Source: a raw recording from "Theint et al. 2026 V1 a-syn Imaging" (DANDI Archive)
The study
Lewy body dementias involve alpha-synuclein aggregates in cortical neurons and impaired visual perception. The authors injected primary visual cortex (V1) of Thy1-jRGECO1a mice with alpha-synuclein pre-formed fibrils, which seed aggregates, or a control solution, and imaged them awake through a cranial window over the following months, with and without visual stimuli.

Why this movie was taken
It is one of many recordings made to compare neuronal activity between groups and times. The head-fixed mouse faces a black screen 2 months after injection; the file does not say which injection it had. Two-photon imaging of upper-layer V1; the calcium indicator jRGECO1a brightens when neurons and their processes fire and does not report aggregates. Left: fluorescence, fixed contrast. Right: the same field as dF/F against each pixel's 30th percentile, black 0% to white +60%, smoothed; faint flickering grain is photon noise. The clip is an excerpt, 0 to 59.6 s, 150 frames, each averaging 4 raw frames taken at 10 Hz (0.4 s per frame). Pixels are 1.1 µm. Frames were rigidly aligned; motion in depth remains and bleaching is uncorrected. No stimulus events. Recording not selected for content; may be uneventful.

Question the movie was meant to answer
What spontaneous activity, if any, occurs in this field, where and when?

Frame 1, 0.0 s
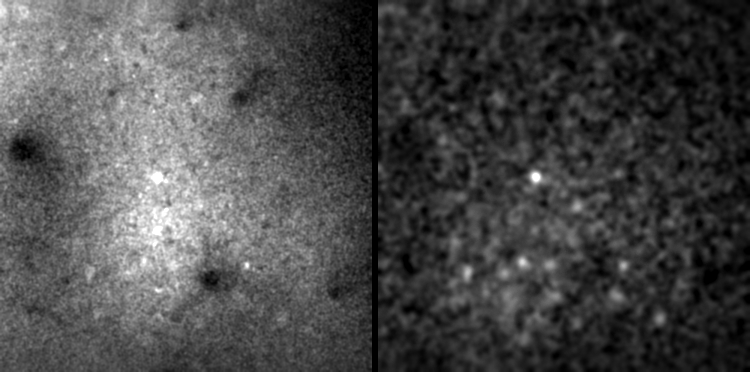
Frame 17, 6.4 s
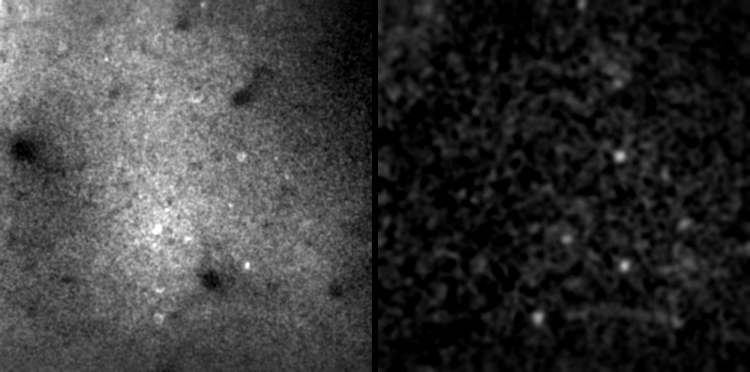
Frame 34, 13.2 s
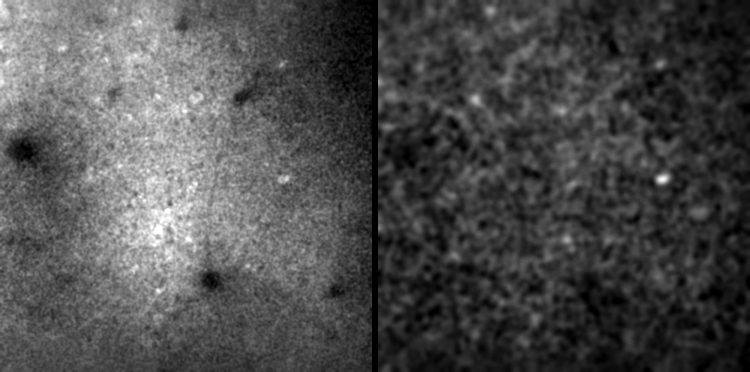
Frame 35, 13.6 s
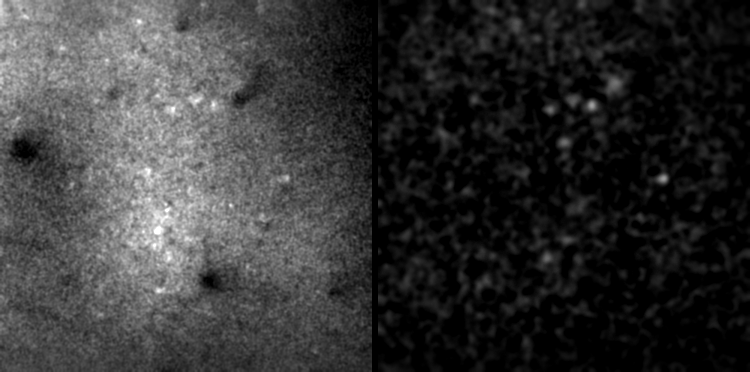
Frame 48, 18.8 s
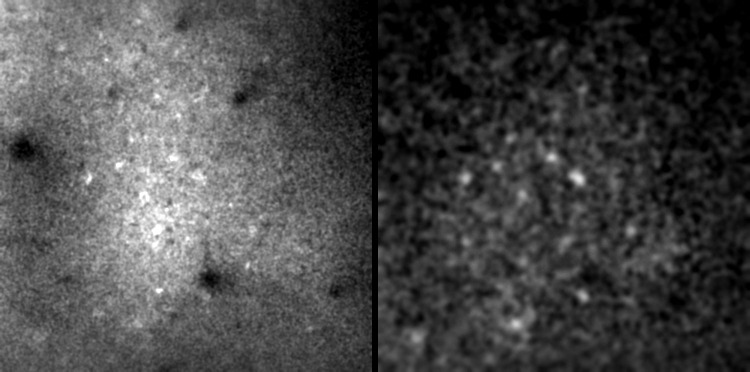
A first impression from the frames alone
A separated pair of cells appears to fire together repeatedly across 50 s. In the close-ups, the site that is saturated at 0.0 s is saturated again at 50.8 s. Both times the low-left cell is raised at its own unchanged site (weakly at 50.8 s), as is a small source right of the lower vessel. The notes report that both the central site and the low-left cell saturate at 45.2 s. Three coincidences of the same two distant sites suggest a recurring ensemble with shared input, which the notes never linked. Recurring co-active groups are known in spontaneous V1 activity; whether this is one is inference. Against it, the low-left cell also fires without the central cell at 40.8 s, the neuropil is raised at 0.0 and 45.2 s, and similar focus at 0.0 and 50.8 s could expose the same structures.

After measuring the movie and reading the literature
Two distant cortex spots brighten together, as others do
In one minute of spontaneous activity, two cell-like spots about 130 µm apart in mouse visual cortex brightened together in 5 of one spot's 12 active episodes, more than timing chance predicts for that pair, but other pairs in the field do as much and the link was not seen in a second recording of the same place during moving gratings.

What went against the finding comes first. In the one other recording of this field, with gratings, the two sites share 1 of 9 central-site episodes and do not correlate; the low-left site is in focus but nearly silent, so the test is weak. The pair is also not special: allowing for all distant pairs, a correlation as large arises by chance in 43% of shuffles.

Within the clip the observation stands. The central and low-left sites brighten together at 0.0, 45.2 and 50.8 s, weakly for the low-left site at the last. They are about 128 µm apart, not 85. Two shared events, at 40.0 and 48.0 s, were missed. In all, 5 of 12 central episodes overlap a low-left episode where 1.3 are expected, and 7 do not. Four of the five fall within 11 s late in the clip; the fifth is the first frame, where the excerpt hides the onset. In the middle third the correlation is only 0.11.

For this pair alone, timing is better than chance: r=0.56 at zero lag, unmatched by shifts, and kept after removing slow changes. Removing the reader's own windows leaves 0.40. Focus is the main artefact risk: the field dims at times and shuffling among similar frames still gives r near 0.2, so focus or shared state may add part, but not all. The short events fit the indicator's published decay.

Could processing have made it? Rigid alignment and the per-pixel baseline act on all sites and would not select two spots. Clipping the dF/F panel at zero can inflate r; the unclipped panel gives 0.40, ranked 20th of 1656 pairs. Averaging to 0.4 s hides firing order, and 600 of 3000 raw frames cannot show whether the link lasts.

Cell identity, shared input and ensemble membership are inferred. Common arousal was not recorded in what I had. Many distant pairs correlate in this field (40 above 0.4, 7 expected) and in another field of this mouse (81 against 9), which fits ordinary structured spontaneous activity. PMC8376248, which I opened, already describes such groups in awake V1, including ones confined to one session. The source paper could not be opened. The injection is unknown, so nothing here bears on synuclein. What remains new is one pair in one minute.

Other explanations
1) Chance coincidence selected by eye, about 0.15. For: family-wise p=0.43; rank 20 of 1656 on the left panel; r 0.11 in the middle third; no repeat with gratings. Against: pair-specific tests, r=0.40 without the reader's windows, 5 of 12 against 1.27 expected.
2) Depth motion exposing both at once, about 0.07. For: field dims about 20% at times; frames 1, 114, 128 are somewhat alike in static structure (88th-94th percentile); static components explain 22-23% of each trace's variance; the cluster-matched null has mean r 0.17-0.23, so focus or slow state may supply part of the 0.56. Against: controls leave r 0.35-0.56; static structures correlate with C at -0.2 and 0.03.
3) Two cross-sections of one neuron's processes, about 0.05. For: Thy1-jRGECO1a also labels layer 5. Against: 7 of 12 C episodes lack LL; C active with LL silent during gratings.
4) Neuropil or scattered light, about 0.03. For: background raised at f1 and f114. Against: annulus subtraction and broad-background regression; 99% of random spots have r with C below 0.29.

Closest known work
Nearest opened: PMC8376248 (passages): spontaneous and evoked co-active ensembles of layer 2/3 neurons in awake mouse V1, pairs tested against circular-shift surrogates, some ensembles seen in one session only. Same: awake V1 facing an unchanging screen, recurring co-activity, same kind of test. Differs: GCaMP, many cells over weeks. What is left as new: only this pair in this mouse.
PMC8643497 (passages): after striatal fibril seeding, pair correlations in somatosensory cortex rose during whisking but did not differ when stationary. Same: pairwise correlation in a synuclein model. Differs: region, seeding, group statistics.
PMC6181368 (passages): Thy1-jRGECO1a half-decay 110-180 ms in anaesthetised V1; nothing on ensembles.
PMC4338011: abstract only, V1 pair correlations awake and anaesthetised.
Not available: PMC12324519 (source), PMC4183303. PMC11785254: searched for pairwise/synchrony, no match.

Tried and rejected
Wide left-panel aperture: C saturates the display, so I used dF/F and checked on the left panel. Population mean as driver: r 0.01 with C, 0.03 with LL. Slow co-modulation: high-pass and within-block rotation leave the link. LL shifted in the grating movie: no nearby point has r above 0.10. Depth jump as the cause of C's one-frame falls: dropped after reading the indicator's kinetics. Vessel source as a firm member: r 0.24 with C and 0.34 with LL, each reached by 2.2% of shifts; but it does follow C during gratings (r 0.38, no shift reaches it), so it stays open.
Corrected from my first version: I called f125, 103 and 123 solo events; at episode level f125 runs on into a shared episode and 103 and 123 follow shared onsets. 'About half of C events lack LL' is now 7 of 12.

